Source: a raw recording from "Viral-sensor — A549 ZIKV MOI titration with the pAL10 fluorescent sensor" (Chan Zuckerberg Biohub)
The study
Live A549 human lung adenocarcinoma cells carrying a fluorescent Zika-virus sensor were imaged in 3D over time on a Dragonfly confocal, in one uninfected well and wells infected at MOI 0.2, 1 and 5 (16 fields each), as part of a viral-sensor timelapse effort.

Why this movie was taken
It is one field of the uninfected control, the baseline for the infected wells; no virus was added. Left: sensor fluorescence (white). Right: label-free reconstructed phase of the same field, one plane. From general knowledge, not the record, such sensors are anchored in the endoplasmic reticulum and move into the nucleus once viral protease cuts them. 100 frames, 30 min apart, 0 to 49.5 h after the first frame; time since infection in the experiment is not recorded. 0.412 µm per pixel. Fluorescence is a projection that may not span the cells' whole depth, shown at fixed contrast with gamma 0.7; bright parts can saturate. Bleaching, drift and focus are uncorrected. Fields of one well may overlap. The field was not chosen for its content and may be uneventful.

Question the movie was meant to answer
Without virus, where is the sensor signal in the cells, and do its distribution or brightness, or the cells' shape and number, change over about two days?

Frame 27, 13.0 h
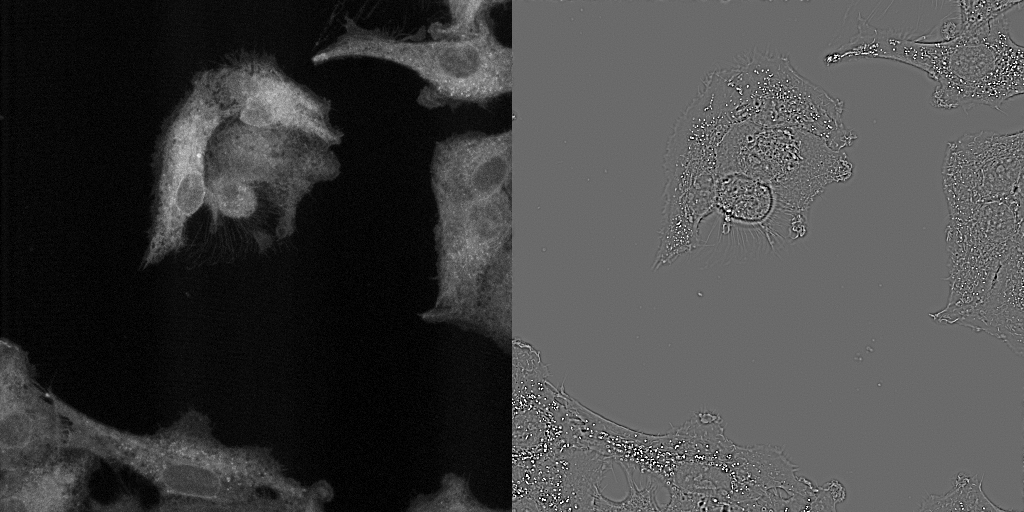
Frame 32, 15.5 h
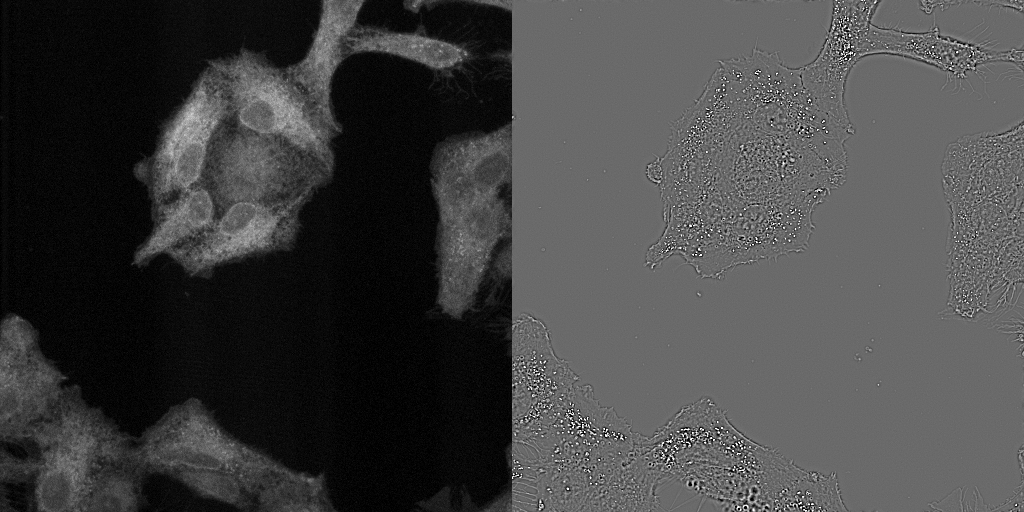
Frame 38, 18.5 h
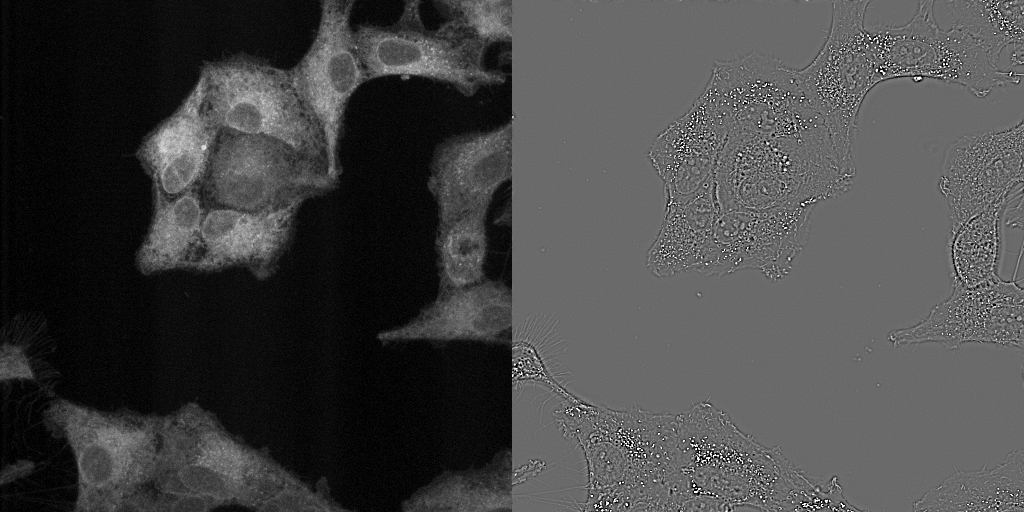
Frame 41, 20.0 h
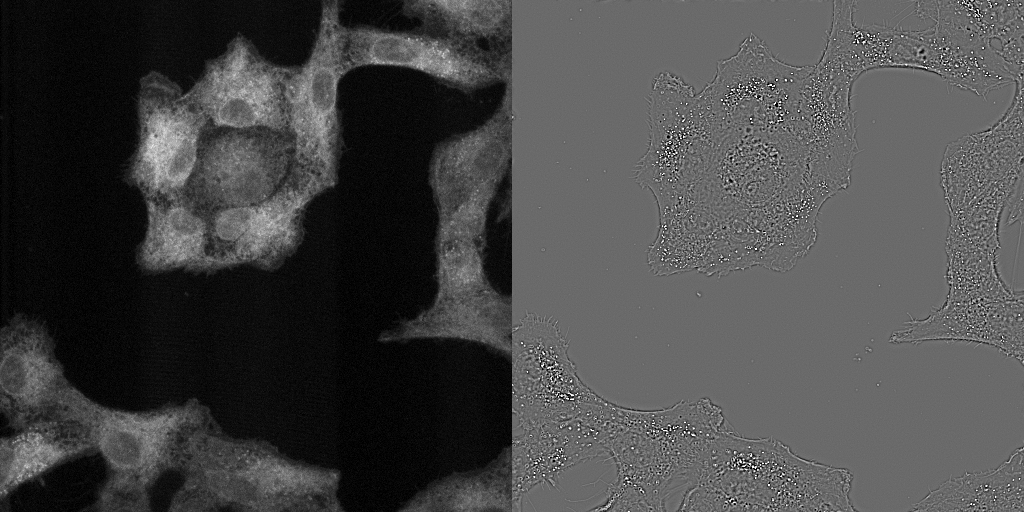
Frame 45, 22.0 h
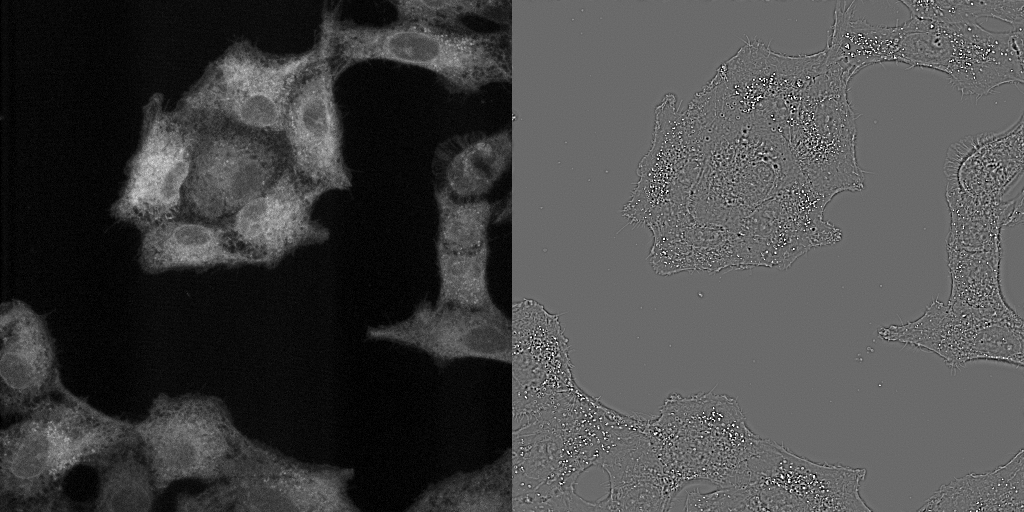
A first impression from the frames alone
The supposedly ER-bound sensor labels retraction fibres and thin ruffles. Seen: fine fibres left by rounding cells are visible in the sensor channel, including looped fibres beside the migrant at 43.5 h, and thin marginal lobes carry a fairly even faint signal. Known: retraction fibres are plasma-membrane tubes with actin cores, and little ER is expected in them. Inference: some sensor, or a fluorescent fragment, may reach the plasma membrane or cytosol. A free fragment with nuclear targeting should brighten nuclei, which is not seen, so mislocalised intact sensor is more likely. Autofluorescence, bleed-through and the gamma display could exaggerate this. It could affect the uncut baseline in infected wells.

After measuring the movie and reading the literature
Zika sensor also lights cells' thin outer fibres
In all ten rounding cells measured across six movies, a fluorescent Zika sensor thought to be held inside the cell also faintly lit the hair-like fibres that the cells left behind; whether it sits in the fibres' outer membrane or in the fluid inside them is untested.

What is not known comes first: no membrane dye, ER marker, sensor-negative cell or immunoblot is available, so where in the fibres the sensor sits is untested.

When A549 cells round up to divide, they stay tied to the dish by fine retraction fibres. The first reader saw these fibres in the channel of a Zika sensor that should sit in the endoplasmic reticulum (ER). That observation holds. Fibres are clear at frames 15, 26-28 and 87-88, match fibres in phase, and thin ruffles are lit at frames 36-37 and 40-41. Saturation or gamma did not create them, nor can projection, since they are fine lines over bare substrate that match the phase plane.

It repeats in 5 of 5 other movies, two from the same well and three from infected wells. In 10 of 10 hand-chosen rosettes fibre signal exceeded cell-free noise, at 5.5-13.8% of the body, and rose with the body's sensor brightness (Spearman 0.89; 0.31 before three misplaced boxes were moved). The one very dim cell had vivid phase fibres and almost no fluorescence. Constant autofluorescence or scatter is therefore unlikely.

Its meaning is open. Most sensor looks membrane-bound: nuclear rims and a granular ring around the chromosome area in mitosis. Five of five nuclei measured show no accumulation, while infected cells do fill their nuclei, so a cut fragment with a working nuclear signal is a poor explanation. Two readings remain: intact sensor escaped to the plasma membrane (about 45%), or a soluble pool lacking nuclear import (about 38%). Fibre brightness fits either. Against the first, a converted cell's cytoplasm (46-71) is dimmer than unconverted sheets (84-90), and spot counts showed no vesicle pool. Against the second, the phase fibres of one converted rounding cell were barely lit, but one small noisy box cannot decide.

No paper accompanies the record. The nearest, PMC9640912, expects uncut reporter at the ER. Escape of an ER-type anchored GFP to the plasma membrane is reported for emerin's transmembrane domain, and retraction fibres are known membrane protrusions. What is left is a modest property of this sensor: useful for seeing cell outlines, and a caution against reading all its uncut signal as ER.

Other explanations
1. Soluble cytosolic sensor (uninserted, or a fragment without an active nuclear signal), about 38%. FOR: soluble GFP enters any protrusion; nuclei are only moderately dark; sheets are evenly lit; geometry allows it. AGAINST: no nuclear accumulation, and one converted MOI 5 cell that rounded and spilled its nuclear signal (frames 51-54): smoother body (CV 0.13-0.23 against 0.21-0.33 in unconverted cells) and phase fibres with ridge signal 6.1 against 4.2 cell-free at frame 53, fluorescence-phase correlation 0.39 (at the edge of the shift search) and 0.21. n=1 and a tiny box: undecided; it does not show that soluble sensor is absent from fibres.
2. Thin ER entering fibres and ruffles, about 12%. FOR: untested without an ER marker, and wide sheets could hold ER. AGAINST: long, fine, even fibres around whole rosettes; little ER is expected there (general knowledge).
3. Autofluorescence, scatter, bleed-through or display, about 5%. FOR: no sensor-negative cells. AGAINST: scaling with sensor and near loss in the one dim cell despite strong phase fibres; no saturation.

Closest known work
Nearest: PMC9640912 (passages read), an ER-anchored, protease-cut GFP-NLS flavivirus reporter in U2OS cells. Same principle; uncut reporter is modelled as colocalising with ER, and mock cells show no nuclear increase. Its anchor is the transferrin-receptor transmembrane segment, with KDEL on the lumenal marker. Fibres or surface signal are not mentioned in the passages read.
PMC12393879 (passages read): GFP fused to the emerin transmembrane domain localises to ER and plasma membrane and reaches lysosomes, so escape of such a GFP is known. Different protein and cells.
PMC4910015 (passages read): HeLa mitotic rounding imaged with GFP and with myristoylated GFP; Gαi1 lies along retraction fibres. No ER sensor.
PMC9950420 (passages read): retraction fibres of migrating cells as membrane protrusions, with TSPAN4-GFP and a membrane dye.
PMC7851548 (dengue/SARS-CoV-2 reporter cited by PMC9640912): not openable.
Left as new: only that this sensor, in A549 cells, visibly marks retraction fibres and ruffles.

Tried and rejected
Spot counts as a test for a post-ER vesicle pool: no separation of infected from control fields, dropped; the puncta seen in converted MOI 5 cells remain unexplained. Fibre geometry: does not separate membrane from soluble label. Converted rounded cell as a soluble control: n=1, undecided. First rosette correlation (rho 0.31, p=0.38) used three misplaced boxes, corrected in a check after viewing the overlay, so not blind. Depth of the chromosome hole in mitosis (0.38-0.56 in unconverted cells; 0.08-0.14 at the darkest point of the converted cell, a check, measured differently) does not decide between membrane and soluble label.

